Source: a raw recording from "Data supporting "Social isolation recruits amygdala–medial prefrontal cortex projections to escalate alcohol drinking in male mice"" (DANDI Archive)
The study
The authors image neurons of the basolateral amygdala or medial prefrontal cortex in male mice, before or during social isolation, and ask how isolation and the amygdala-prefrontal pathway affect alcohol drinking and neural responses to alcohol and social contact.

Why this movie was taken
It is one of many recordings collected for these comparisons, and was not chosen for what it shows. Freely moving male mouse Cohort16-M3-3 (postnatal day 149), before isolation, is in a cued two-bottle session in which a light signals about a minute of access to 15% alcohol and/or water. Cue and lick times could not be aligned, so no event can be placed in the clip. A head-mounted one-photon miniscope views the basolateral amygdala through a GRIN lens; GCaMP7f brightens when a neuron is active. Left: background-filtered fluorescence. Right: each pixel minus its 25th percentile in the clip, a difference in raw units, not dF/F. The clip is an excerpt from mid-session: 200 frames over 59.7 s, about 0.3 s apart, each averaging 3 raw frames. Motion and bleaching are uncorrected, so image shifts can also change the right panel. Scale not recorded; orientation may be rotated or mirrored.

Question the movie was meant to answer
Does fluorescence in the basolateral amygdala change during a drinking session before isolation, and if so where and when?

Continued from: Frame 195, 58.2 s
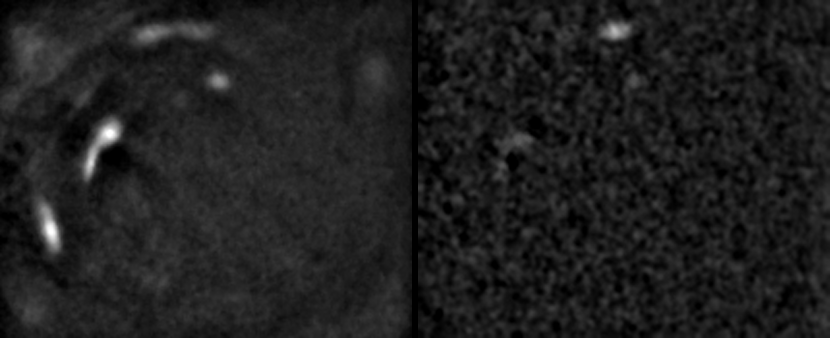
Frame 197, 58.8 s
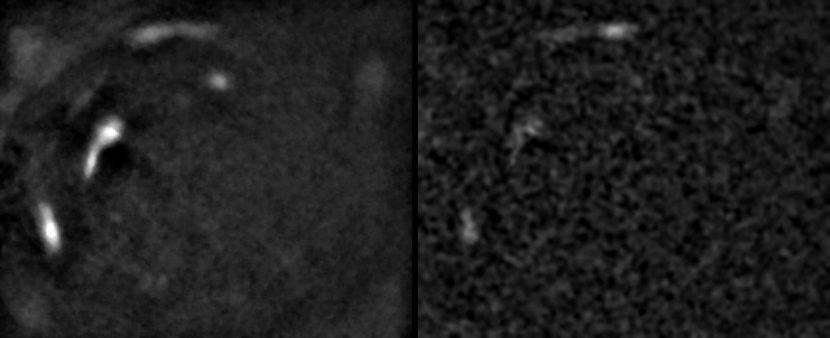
The amygdala tissue appears to shift or refocus under the lens again, while the two neurons that fired most recently finish clearing calcium. The tailed source's flanking losses at 58.2 s almost vanish by 58.5 s, and a thin gain then follows its body and tail at 58.8 s. Over the same 0.6 s, the lower elongated source goes from no change to a clear gain, and a weak gain spreads into the upper source's originally bright part. Small, near-simultaneous gains in separate cells, with a nearby oblique process looking crisper at 58.8 s than at 58.5 s, repeat the pattern near 44.4 s and fit focus or position better than co-activation, though weak shared input cannot be excluded.

The far-end neuron keeps a moderate excess that continues to fall slowly, as expected late in a transient. The compact cell's remaining trace is back at or below its level just before the burst, so its clearance is nearly complete about twelve seconds after its peak. No new firing is evident.

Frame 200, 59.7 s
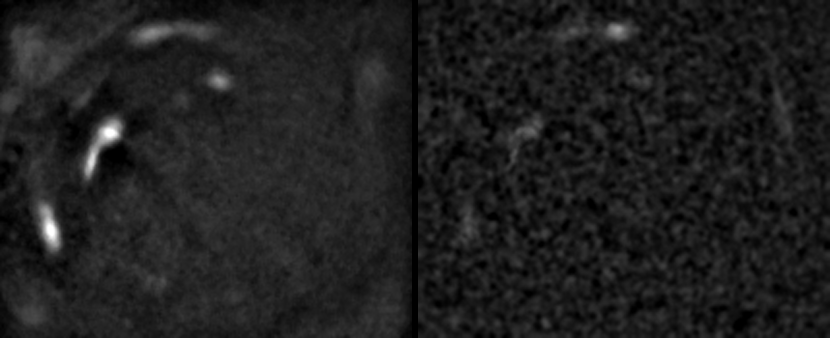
The far-end neuron of the upper elongated source is still clearing calcium as the clip ends: its excess remains the strongest present, at about a quarter of its peak by 59.7 s, some five seconds after that peak. The weak gain reaching into its neighbour persists along with small gains in the tailed source, which suggests position or focus rather than firing.

The lower source's gain drops by 59.1 s and only flickers afterward, while the tailed source loses and regains its tail gain within 0.6 s; both changes again favour tissue jitter or focus over firing. Around the compact cell a faint, ring-like gain returns, with a thin dark line below it at 59.7 s. A slightly blurred soma and shifted neurite or vessel could explain this better than renewed spiking.

The first margin band returns thinly at 59.4 s and sharpens by 59.7 s, too late to tell calcium from tilt. Across the clip, clear activity is confined to three neighbouring units: the compact cell and the far and bright ends of the upper elongated source. Its link to cue, alcohol or water cannot be assigned.

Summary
Basolateral amygdala projection neurons, held sparse by local inhibition, are known from other work to assign value to cues and tastes. Spikes admit calcium; GCaMP7f reports it quickly and dims more slowly. Here most of the field stayed near baseline for a minute, and three neighbouring units gave the clearest responses. The bright end of the upper elongated source rose from 3.6 s, peaked near 5.4 s and declined over more than ten seconds, with some tilt mixed in. Its far-end neighbour rose at 18.9 s, peaked near 20.4 s and cleared by about 25 s; smaller rises in the same place followed at 30.6, 41.1 (partly motion) and 49.8 s. The compact cell jumped at 46.8 s, lighting a long process, peaked near 47.1–47.4 s, lost half its signal in under three seconds and fell for about twelve. The far-end neuron then jumped at 53.7 s and was still clearing at 59.7 s. The tailed and lower elongated sources stayed bright, but their changes mostly showed paired gain and loss or shared flicker, which fits tissue shift or focus change. Probably the active cells received bursts of drive while inhibition or weak input left the others quiet.

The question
Partly answered. Fluorescence did change, locally and at several times: in the bright end of the upper source from 3.6 s (clear at 10.2 s), in the far-end neuron at 18.9–25 s (shown at 19.5 s), 30.6–34.8 s and 53.7–59.7 s, and in the compact cell and its process from 46.8 s (still strong at 51.0 s, nearly gone by 58.8 s). Fixed position, gains too large for the measured shifts and slow decay make the largest of these convincing. Weak changes elsewhere, including the 0.0 s and 41.4 s patterns, cannot be separated from motion or focus. No broad recruitment was visible, though unlabelled, deep or weakly active cells would be missed. Without cue and lick times, or later recordings, the movie cannot link activity to cue, alcohol, water or isolation.

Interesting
1. The compact cell's process brightened with its soma at 46.8 s but was nearly lost by 48.0 s. It may be a dendrite invaded by back-propagating spikes and cleared faster because it is thin. The timing is fairly secure; the identity is uncertain, since a weak signal also sinks into noise sooner. Two-photon imaging with patch recording of labelled cells could test this.

2. The far-end neuron rose repeatedly, and its strongest rise came about seven seconds after the compact cell's. This could reflect recurring input or a sequence, but one ordered pair may be chance, and the 41.1 and 49.8 s rises are doubtful. Motion-corrected traces over many sessions, tested against shuffled event times, would tell.

3. Two separate bands flickered at the lens margin. The one beyond the compact cell began near the far-end neuron's rises at 18.9 and 49.8 s, which could mean shared neuropil input or lens tilt. The one opposite the upper source appeared at 23.4 s, peaked near 26.7 s and returned at 38.4 s, fading more slowly than the tissue shifts, so it may be an edge-smeared cell; I am unsure. Head acceleration records and a calcium-insensitive fluorophore in the same field would separate these.

